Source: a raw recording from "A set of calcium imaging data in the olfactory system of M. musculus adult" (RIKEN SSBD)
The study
Two-photon GCaMP imaging of olfactory sensory neurons and of mitral/tufted cell dendrites in the olfactory bulb of living adult mice, with nasal airflow controlled. The collection varies airflow rate, odor, dilution, and periodic versus continuous airflow; each movie is one trial.

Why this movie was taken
It is one trial of a concentration series, here benzaldehyde 1:2700 (name and dilution inferred from the label 'Bz2700'), in a tracheotomized mouse with artificial sniffing, one cycle per 0.6 s (inferred). The indicator is GCaMP3; the signal is taken to come from mitral/tufted dendrites in glomeruli (inferred). Both panels show the same 509 x 24 µm strip. Top, gray: fluorescence. Bottom: dF/F against the mean of 48-53 s; black no change, red +30%, yellow +80%, white +150% or more (clipped), blue -25%, cyan -50%. 207 frames, 0.106 s apart, each the mean of 3 scans, cover 48.0-69.8 s of a 73 s recording. Stimulus times are not recorded; odor onset near 55 s is inferred from sampled trials of the series. There is no motion or bleaching correction, so tissue movement can also change dF/F. No glomeruli are labelled.

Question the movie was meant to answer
Does fluorescence change along the strip around odor presentation at this dilution and, if so, where, when, in which direction, and with what relation to the sniff cycle?

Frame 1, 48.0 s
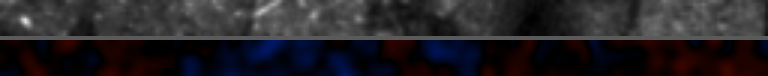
The strip crosses the glomerular layer of the olfactory bulb, where axons of sensory neurons expressing the same odorant receptor converge on a glomerulus and release glutamate onto the apical tufts of mitral and tufted cells. Periglomerular and short-axon cells shape that drive by inhibition, so an odor can excite some glomeruli and suppress others. GCaMP3, taken to be in the mitral/tufted dendrites, reports the resulting calcium entry, though more slowly than the spikes themselves. Because the mouse breathes through a tracheotomy, the pump sets nasal airflow at one sniff per 0.6 s. Airflow alone can drive sensory neurons, in other work partly through their mechanosensitivity, so even clean air may pace the bulb. Benzaldehyde will test which dendrites respond beyond that pacing.

The dendrites are now in their pre-odor state. Resting fluorescence shows mottled neuropil, a thin bright process that is probably a dendrite, and dim gaps that may be vessels or borders between glomeruli. Calcium signal sits close to baseline: the middle stretch is slightly low and the stretch beyond the widest dim gap slightly high. These weak patches could reflect sniff phase, spontaneous activity, noise or tissue movement; one frame cannot separate them.

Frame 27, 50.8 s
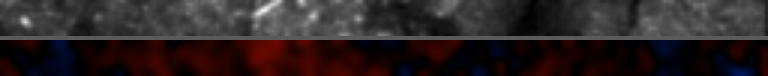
Even before odor, the dendrites already beat with the artificial sniff. The bright-process compartment peaks at 48.4, 49.1, 49.7, 50.2 and 50.8 s and dips between, by about 10% either way, and the tufts on either side of it ripple with it. Each puff of clean air probably makes sensory axons release a little glutamate, as expected where about half of glomeruli receive airflow-driven input [PMC13116878]. Dips such as that at 49.4 s, nearly strip-wide, are thus ordinary sniff troughs. The ripple stops near the edge seen in resting fluorescence, as expected if its tufts share input from one set of sensory axons and are coupled to each other, so pixel noise cannot explain it.

Compartments still diverge: at 50.3 s the far end is slightly raised while the stretch before the widest gap is low, which a uniform brightness change cannot explain. Peaks also differ in size from sniff to sniff (about +11% at 48.4 s, +6% at 49.1 s), so spontaneous activity or local inhibition probably adds variation. Any benzaldehyde response must exceed this background.

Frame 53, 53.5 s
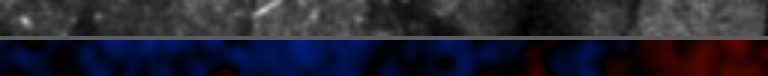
Still before the inferred odor time, the dendrites keep pace with airflow. The bright-process compartment peaks at 51.5, 52.0, 52.7 and 53.2 s, an even 0.6 s apart, swinging about 10% either way. The tufts on its near side follow at about 5%, and so does the stretch before the widest gap, its rises coming slightly earlier than those of the bright-process tufts. The strip itself stays laterally in place, so sniff-locked sensory input is the likeliest cause, though movement in depth is harder to exclude.

The stretch before the widest gap rises to only about +13% at 52.6 s and falls again by 52.8 s. It was near baseline at a similar phase at 50.8 s, so its gain varies between sniffs. The far-end dendrites barely follow the sniff: they dip at 52.5 s, then hold a slower rise of about +12% around 53.3 s that spans most of a cycle. Weak airflow input plus spontaneous activity could explain this. No sustained response has begun.

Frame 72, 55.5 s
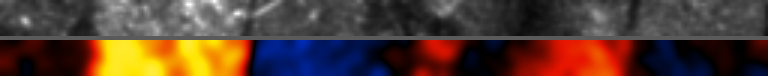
The dendrites now respond strongly, close to the inferred benzaldehyde onset. The glomerulus-sized compartment adjoining the bright process, on the side away from the widest gap, goes from near baseline at 55.3 s to about +30% at 55.4 s and over +70% at 55.5 s. Its puncta brighten in place and the rise stops sharply at its borders, so tissue movement is an unlikely cause. Sensory axons whose receptor binds benzaldehyde probably release glutamate onto these tufts within one sniff. Tufts just beyond the widest gap rise less, to about +35%, and a small roundish structure before it to nearly +20%, perhaps through lower-affinity receptors.

The bright-process compartment dips instead, although one cycle earlier, at 54.9-55.0 s, it was rising. Lateral inhibition could explain this, but its dip at 54.1 s was similar, so suppression is not yet established.

Until 55.1 s the clean-air rhythm had continued, with the bright-process tufts peaking at 53.8, 54.5 and 55.1 s. The far end dips between about 54.0 and 54.4 s, outlasting a sniff trough, so it still follows the pump poorly.

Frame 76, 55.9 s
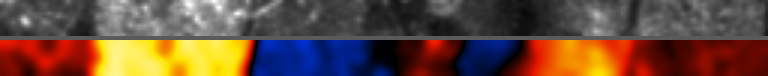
The activated glomerulus follows its first odor-laden sniff while a second wave of excitation begins elsewhere. The strongly driven tufts reach nearly +90% at 55.6 s, sag to +75% at 55.8 s, then climb past +90% at 55.9 s. Tufts beyond the widest gap do the same at a lower level, about +44, +33 and +57%. Both therefore feel the pause between inhalations, but GCaMP3's slow decay, prolonged transmitter release or persistent dendritic depolarization keeps most of the signal.

At 55.9 s the near-end neuropil beside the strong glomerulus reaches about +20% and the far end turns weakly positive. This timing fits the next sniff, about one cycle after the first rise, but a single frame cannot exclude movement for the weak changes.

The bright-process compartment misses a sniff altogether: its rhythm predicted a peak near 55.6 s, yet it sinks to -15%, below any pre-odor trough. This strengthens the case for suppression, probably through periglomerular or short-axon cells. The stretch just before the widest gap also drops to about -6% without its usual upswing, so inhibition may be reaching there too.

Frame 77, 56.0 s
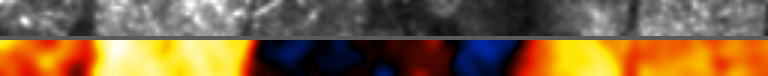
The second wave becomes a strong, widespread excitation within about 0.1 s. The far-end dendrites jump from weakly positive to roughly +55%, the near-end neuropil rises to about +50%, and the tufts beyond the widest gap reach about +85%. The glomerulus activated first climbs further, above +100%. Far-end puncta brighten in place, so the weak rise at 55.9 s was probably the start of a real response rather than movement. Coming one cycle after the first rise, it fits a second sniff delivering more benzaldehyde to the epithelium and recruiting less sensitive receptors; summed sensory input or weakened inhibition could also contribute.

The bright-process compartment recovers from -14% to just below baseline in the same frame, as the new sniff arrives, while the stretch before the widest gap stays low. Suppression of the former has so far cost it a single sniff, as if inhibition fell hardest on the first odor-laden inhalation and sniff-locked drive then began to overcome it, though light from active neuropil out of focus could add signal.

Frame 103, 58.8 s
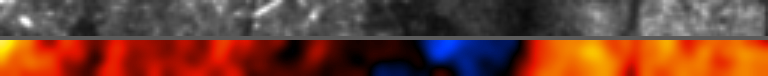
The glomeruli now separate by time course while every excited one rides the 0.6 s sniff. The first-activated tufts peak at about +115% at 56.2 s, then lose height sniff by sniff: about +90% at 57.4 s, +73% at 57.8 s and +55% at 58.4 s, with +23% in the trough at 58.8 s. The near end, far end and tufts beyond the widest gap peak at 56.7-56.8 s, near +85, +105 and +100%. The tufts beyond the gap still return to about +95% at 58.5 s. Falling odor would not spare them, so receptor adaptation or feedback inhibition of release from the first glomerulus's axons is more likely.

The bright-process compartment regains its sniff peak at 56.2 s and reaches about +30% on each later sniff, falling to near baseline between. Its suppression was therefore brief, giving way to stronger sniff-locked drive, perhaps added odor input.

The stretch before the widest gap does the reverse. It settles about 7% below baseline and its sniff ripple nearly vanishes, while the roundish structure, raised at 55.5 s, fades to about -12% by 57.6 s. Sustained inhibition of airflow-driven input would explain both changes. Other compartments stay in place, but a local shift in depth remains possible.

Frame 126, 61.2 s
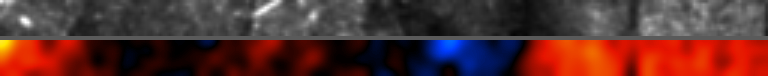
The dendrites ride the artificial sniff while their odor response fades at different rates. Excited compartments peak at about 59.1, 59.7, 60.3 and 60.9 s and dip between, as expected if each inhalation renews glutamate release onto the tufts. The glomeruli keep different phases: the first-activated tufts peak earliest, while the bright-process and far-end dendrites peak about 0.08 s later. Faster, higher-affinity input to the former or early inhibition of the latter could set this order, and a shared focus shift would not produce it.

The first-activated tufts rebound after 58.8 s, so part of that fall was a sniff trough. Their decline is still real: peaks drop from about +43% to +24% and the 61.2 s trough reaches +3%. The near end, the far end and the tufts beyond the widest gap lose far less, still peaking near +60, +55 and +80% at 60.9 s, and the bright-process peaks hold at +30%. Adaptation or presynaptic inhibition remains plausible.

The stretch before the widest gap stays low and almost flat, although clean air alone had moved it by about 6% each way. That loss of drive favours lasting inhibition over a change in blood volume.

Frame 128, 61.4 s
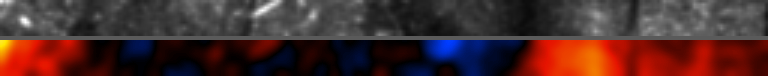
The dendrites fail to make the next sniff peak, the first sign that odor drive is ending. The far end falls from roughly +30% at 61.2 s to +17% at 61.4 s, evenly along its length and with its puncta in place. The tufts beyond the widest gap, just across a narrow dark boundary, stay near +40-45% after a small bump at 61.3 s, and the near end holds near +30%. One cycle earlier, at 60.8 s, all three were climbing steeply. Inhaled benzaldehyde has therefore probably dropped, and some glomeruli hold their residual response longer than others. Longer sensory firing, stronger dendritic self-excitation or weaker inhibition could each sustain them.

The bright-process compartment slips to about baseline, although the rhythm predicted an upstroke there too, and the first-activated tufts are also near baseline. The stretch before the widest gap stays low, with no sign of phasic inhibition.

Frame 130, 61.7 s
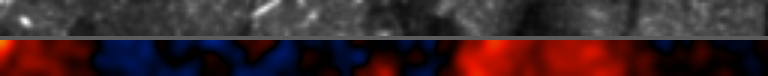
The dendrites across most of the strip lose calcium signal just when the established rhythm predicted another peak, so inhaled benzaldehyde has probably gone, about 6 s after the response began. At 61.7 s the far end is at baseline, the first-activated tufts are slightly below it, and the near end and the tufts beyond the widest gap have eased to about +15-20%. The bright-process compartment also skips its peak, sitting at or below baseline, as it did on the first odor-laden sniff. Their falling together favours odor clearance over adaptation, which had been gradual and confined mainly to one glomerulus.

The stretch before the widest gap does the opposite, climbing within about 0.2 s from -6% to roughly +25%, and its roundish structure and fine texture reappear. The rise coincides with the collapse of its neighbours and ends a long loss of sniff ripple, so release from inhibition, or an odor-offset excitation, is a strong candidate. The bright process stays put, but a local shift in depth cannot be excluded. So abrupt a reversal argues against slow blood-volume change.

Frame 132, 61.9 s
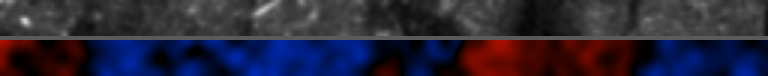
The benzaldehyde response has now almost drained from the strip. By 61.9 s the bright-process compartment has dropped to about 12% below baseline and the first-activated tufts and far end to about 8% below. Glutamate release probably pauses between inhalations, with little residual odor-driven calcium left to mask the pause. For the bright-process dendrites this ends a whole cycle without a peak, as deep as their deepest pre-odor trough, so brief inhibition as the odor leaves may add to it.

The near end fades to a patchy +5%, while the tufts beyond the widest gap ease from about +20% to +10%, so they share the decline but keep a residual response. The stretch just before that gap stays positive, easing from about +25% at 61.7 s to +14%. A rise that peaks at the expected sniff phase and then sags fits returning airflow drive, though it has lasted less than one sniff, so neither late excitation nor a local focus shift is excluded.

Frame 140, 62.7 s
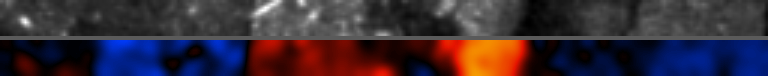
The glomerulus just before the widest gap now fires its own strong response as its neighbours fall quiet. Its tufts jump from about +13% at 62.0 s to +50% at 62.2 s, ease to about +35% by 62.5 s and climb again past +50% at 62.7 s. The bright-process compartment, below baseline at 62.0 s, rises at those same two moments and sags between them. That spacing of about one cycle suggests clean-air sniff drive has returned, amplified in the first. It had swung only about 6% either way before odor.

Meanwhile the first-activated tufts sink to about 10% below baseline, the far end stays low and the tufts beyond the gap lose their residual response. Post-odor rebound or release from lateral inhibition could explain this reciprocal switch; cells excited at odor offset are known around glomeruli [PMC3578271]. The tufts brighten in place within sharp borders and the sniff ripple returns with them, so a focus shift alone looks insufficient and earlier suppression here is plausible.

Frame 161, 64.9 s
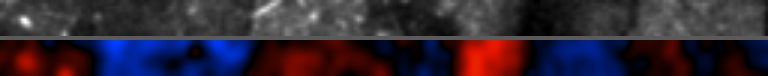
The bulb holds its post-odor reversal: glomeruli that answered benzaldehyde early stay quiet while two others follow the sniff. The tufts just before the widest gap swing between about +30% and +55%, several cycles after their jump, and ripple together with the bright-process compartment, which swings between about baseline and +30%. Both sag at 63.1 s, peak near 63.5, 64.0 and 64.6 s and sag again by 64.9 s. This is the 0.6 s rhythm riding on a raised level, with sensory input probably renewed each cycle while self-excitation, reduced inhibition or GCaMP3's slow decay fills the pauses.

The first-activated tufts remain about 10% low, and the ripple that clean air gave them before odor, about 5% either way, is almost gone. This is no ordinary sniff trough. Adapted sensory neurons, presynaptic inhibition or after-hyperpolarization could mute their airflow drive; bleaching or a shared focus shift would not remove their ripple alone.

The far end rises slowly from below baseline to about +15% at 64.3 s, then fades by 65 s. This bump spans two cycles and resembles its slow pre-odor rise, so spontaneous or irregular input seems likelier than renewed odor drive.

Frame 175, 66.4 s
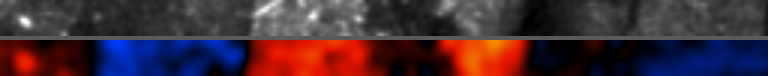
The bright-process tufts and those just before the widest gap now follow the artificial sniff together. The former swing from about +5-8% at 64.9, 65.5 and 66.1-66.2 s to roughly +30% at 65.2, 65.8 and 66.4 s, matching the 0.6 s cycle. Each inhalation probably renews sensory glutamate release. The latter ripple in phase between about +20-28% and +40-50%, well above their pre-odor level, so something, perhaps self-excitation or reduced inhibition, keeps their calcium high between sniffs.

The intervening first-activated tufts stay about 12% low with almost no ripple. Such sharp borders argue against pump-linked movement of the whole strip, though local focus changes could still contribute.

The other early responders now separate: tufts beyond the gap recover from about -10% to baseline and regain a faint sniff ripple, while the far end drifts to about 8% below it without one. Recovery from adaptation or inhibition thus probably differs between glomeruli; shared bleaching alone cannot produce opposite drifts.

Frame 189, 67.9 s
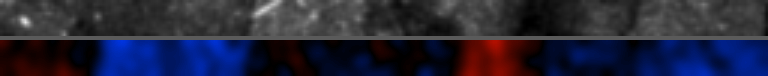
The dendrites still follow the sniff, on a slowly sinking floor. In the bright-process compartment, calcium peaks ease from about +29% at 66.4 s to +28% at 66.9 s and +24% at 67.6 s, while the troughs sink from roughly +4% at 66.7 s to baseline by 67.9 s. The tufts just before the widest gap keep peaks of +41-44% on the same sniffs, but their troughs drop from +20% to about +13% at 67.9 s. A sinking floor with nearly preserved peaks suggests that airflow drive persists while the carry-over between sniffs weakens, through less self-excitation or returning inhibition.

Tufts beyond the gap show a weak ripple in the same phase, which suggests airflow drive is re-emerging there. The first-activated tufts remain about 13% low and nearly flat, so they show no sign of recovery. A bright near-end punctum, possibly a dendrite or small cell body, fades from about +30% at 67.0 s to +5% at 67.9 s over two sniffs, as a falling drive or slow calcium clearance would produce.

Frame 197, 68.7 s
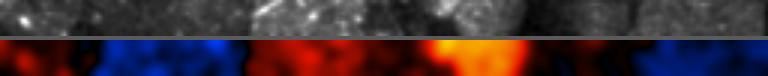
The tufts just before the widest gap respond more strongly to the latest sniff. Their calcium signal climbs from a +13% trough to +42% at 68.2 s, sags to about +15% at 68.5 s, then reaches roughly +55% by 68.7 s. The bright-process compartment rises at the same moments, one cycle apart, so inhalation probably still renews sensory glutamate release onto both.

Yet the second rise is larger in the first and smaller in the second (about +24%, then +19%). Gain therefore varies between sniffs within each glomerulus, perhaps through dendritic self-excitation or changing inhibition. The strongest rise, up to about +75%, is at the roundish structure, whose sniff peaks have grown over four cycles. It may be a juxtaglomerular cell body or dendrite gaining drive, though a slow local focus shift could also raise it.

The tufts beyond the gap ripple weakly around baseline, and the near-end punctum regains its signal. The first-activated tufts stay about 12% low, still nearly unresponsive to airflow.

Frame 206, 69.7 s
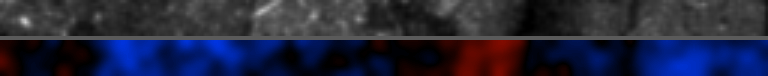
The dendrites complete one more sniff cycle on a falling level. In the tufts just before the widest gap, calcium signal drops from about +54% at 68.7 s to +25% at 69.2 s, recovers only to about +39% at 69.4 s, then sinks to roughly +12% by 69.7 s. The bright-process compartment follows in phase, from about +19% to baseline, back to +16%, then slightly below baseline. Each inhalation probably still renews sensory glutamate release, while self-excitation weakens or inhibition returns. The similar trough at 67.9 s was followed by larger peaks, so this need not be the end.

Puncta brighten in place with each peak, without a matching gain in relative contrast, so there is little sign that pump-linked focus shift makes the ripple. The near-end punctum reaches baseline by 69.1 s and partly recovers at 69.4 s, so it too follows the sniff as its level falls.

The first-activated tufts and far end remain about 10-13% low with little ripple. Their early odor responses have therefore given way to a persistent deficit, through adaptation, inhibition, bleaching or drift.

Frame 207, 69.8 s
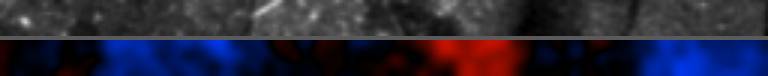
The next sniff cycle is probably starting as the record ends. In the tufts just before the widest gap, calcium signal climbs within one frame from about +12% to near +20%, while the bright-process compartment returns from slightly below baseline to it. The last peak was at 69.4 s, so this upstroke fits the 0.6 s cycle, with inhalation probably renewing sensory glutamate release onto both. It also weakens any reading of 69.7 s as the end of activity.

The roundish structure at the margin facing the bright process gains most, from about +3% to +14%, continuing its recent strong sniff responses, although low resting fluorescence there magnifies small changes.

The first-activated tufts and far end stay about 10-15% low. The trial therefore ends with two early benzaldehyde responders depressed and a late-responding glomerulus still active; adaptation, altered inhibition and uncorrected drift or bleaching cannot be separated here.

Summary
In each glomerulus, sensory axons sharing one receptor excite mitral/tufted tufts, while periglomerular and short-axon cells inhibit them. GCaMP3, taken to be in those tufts, reports the resulting calcium entry. From 48 to 55 s most compartments already rippled at the pump's 0.6 s sniff in clean air, by up to about 10%. At 55.4-55.5 s one glomerulus jumped to over +70%, probably on the first odor-laden sniff, and tufts beyond the widest gap rose to about +40%. About one cycle later (55.9-56.0 s) those tufts, the near end and the far end rose strongly. The bright-process compartment missed one sniff (55.4-55.9 s), then rippled with larger peaks (about +30%). The first-activated tufts declined steadily from 56.2 s, while the other responders stayed high through the 60.9 s sniff and collapsed together between 61.2 and 62 s. The tufts just before the widest gap sat slightly low and almost without ripple during the odor. They rose from 61.6 s to over +50% by 62.3 s and followed the sniff, with the bright-process compartment, to 69.8 s. The first-activated tufts stayed 10-13% low.

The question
Largely answered for fluorescence. It changes near the inferred odor onset: increases begin at 55.4 s in one glomerulus and by 56.0 s in most of the strip, last about 6 s, and end within about 1 s. Decreases are smaller: one skipped sniff, to about -15%, in the bright-process compartment, and about 7% below baseline with a lost ripple before the widest gap, where a local focus shift is not fully excluded. The late rise there begins as the other responses end, but one trial cannot prove its link to odor. The ripple has a 0.60 s period throughout, in clean air as well as odor. During odor the first-activated tufts peak about 0.08 s before the bright-process and far-end dendrites. Glomeruli gain or lose ripple independently and the strip shows almost no lateral movement, so motion is unlikely to be the main cause. Without stimulus or pump traces, true latency and absolute sniff phase remain unknown.

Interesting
1. Glomeruli exchange roles: within about 0.2-0.3 s at 61.5 s, the stretch before the widest gap goes from low and flat to excited as its neighbours collapse. This could be release from lateral inhibition, rebound or odor-offset excitation; suppression of some mitral/tufted glomeruli grows with excitation of others [PMC11908152], and offset responses occur in juxtaglomerular cells [PMC3578271]. Confidence is high for the pattern, low for the cause. Blocking GABA receptors locally, or imaging sensory axons and tufts together, would help; blank trials and different odor durations would show whether it tracks odor offset.

2. The first-activated tufts lose both baseline signal and sniff ripple (about 5% before odor, under 1% after) through 69.8 s. Receptor adaptation or presynaptic inhibition could mute their airflow drive; after longer odor exposure, habituation is mainly peripheral [PMC4585128]. Confidence is high for the lost ripple, moderate for the lowered baseline, because bleaching and drift are uncorrected. A calcium-independent red reference, longer recordings and GABA-B block would test it.

3. Recruitment comes in two steps, one cycle apart (55.4 and 55.9-56.0 s), perhaps because odor builds up and reaches less sensitive receptors. Confidence is high for timing, low for mechanism. Repeated trials with onset locked to sniff phase, across dilutions and sniff periods, should shift the second step predictably.

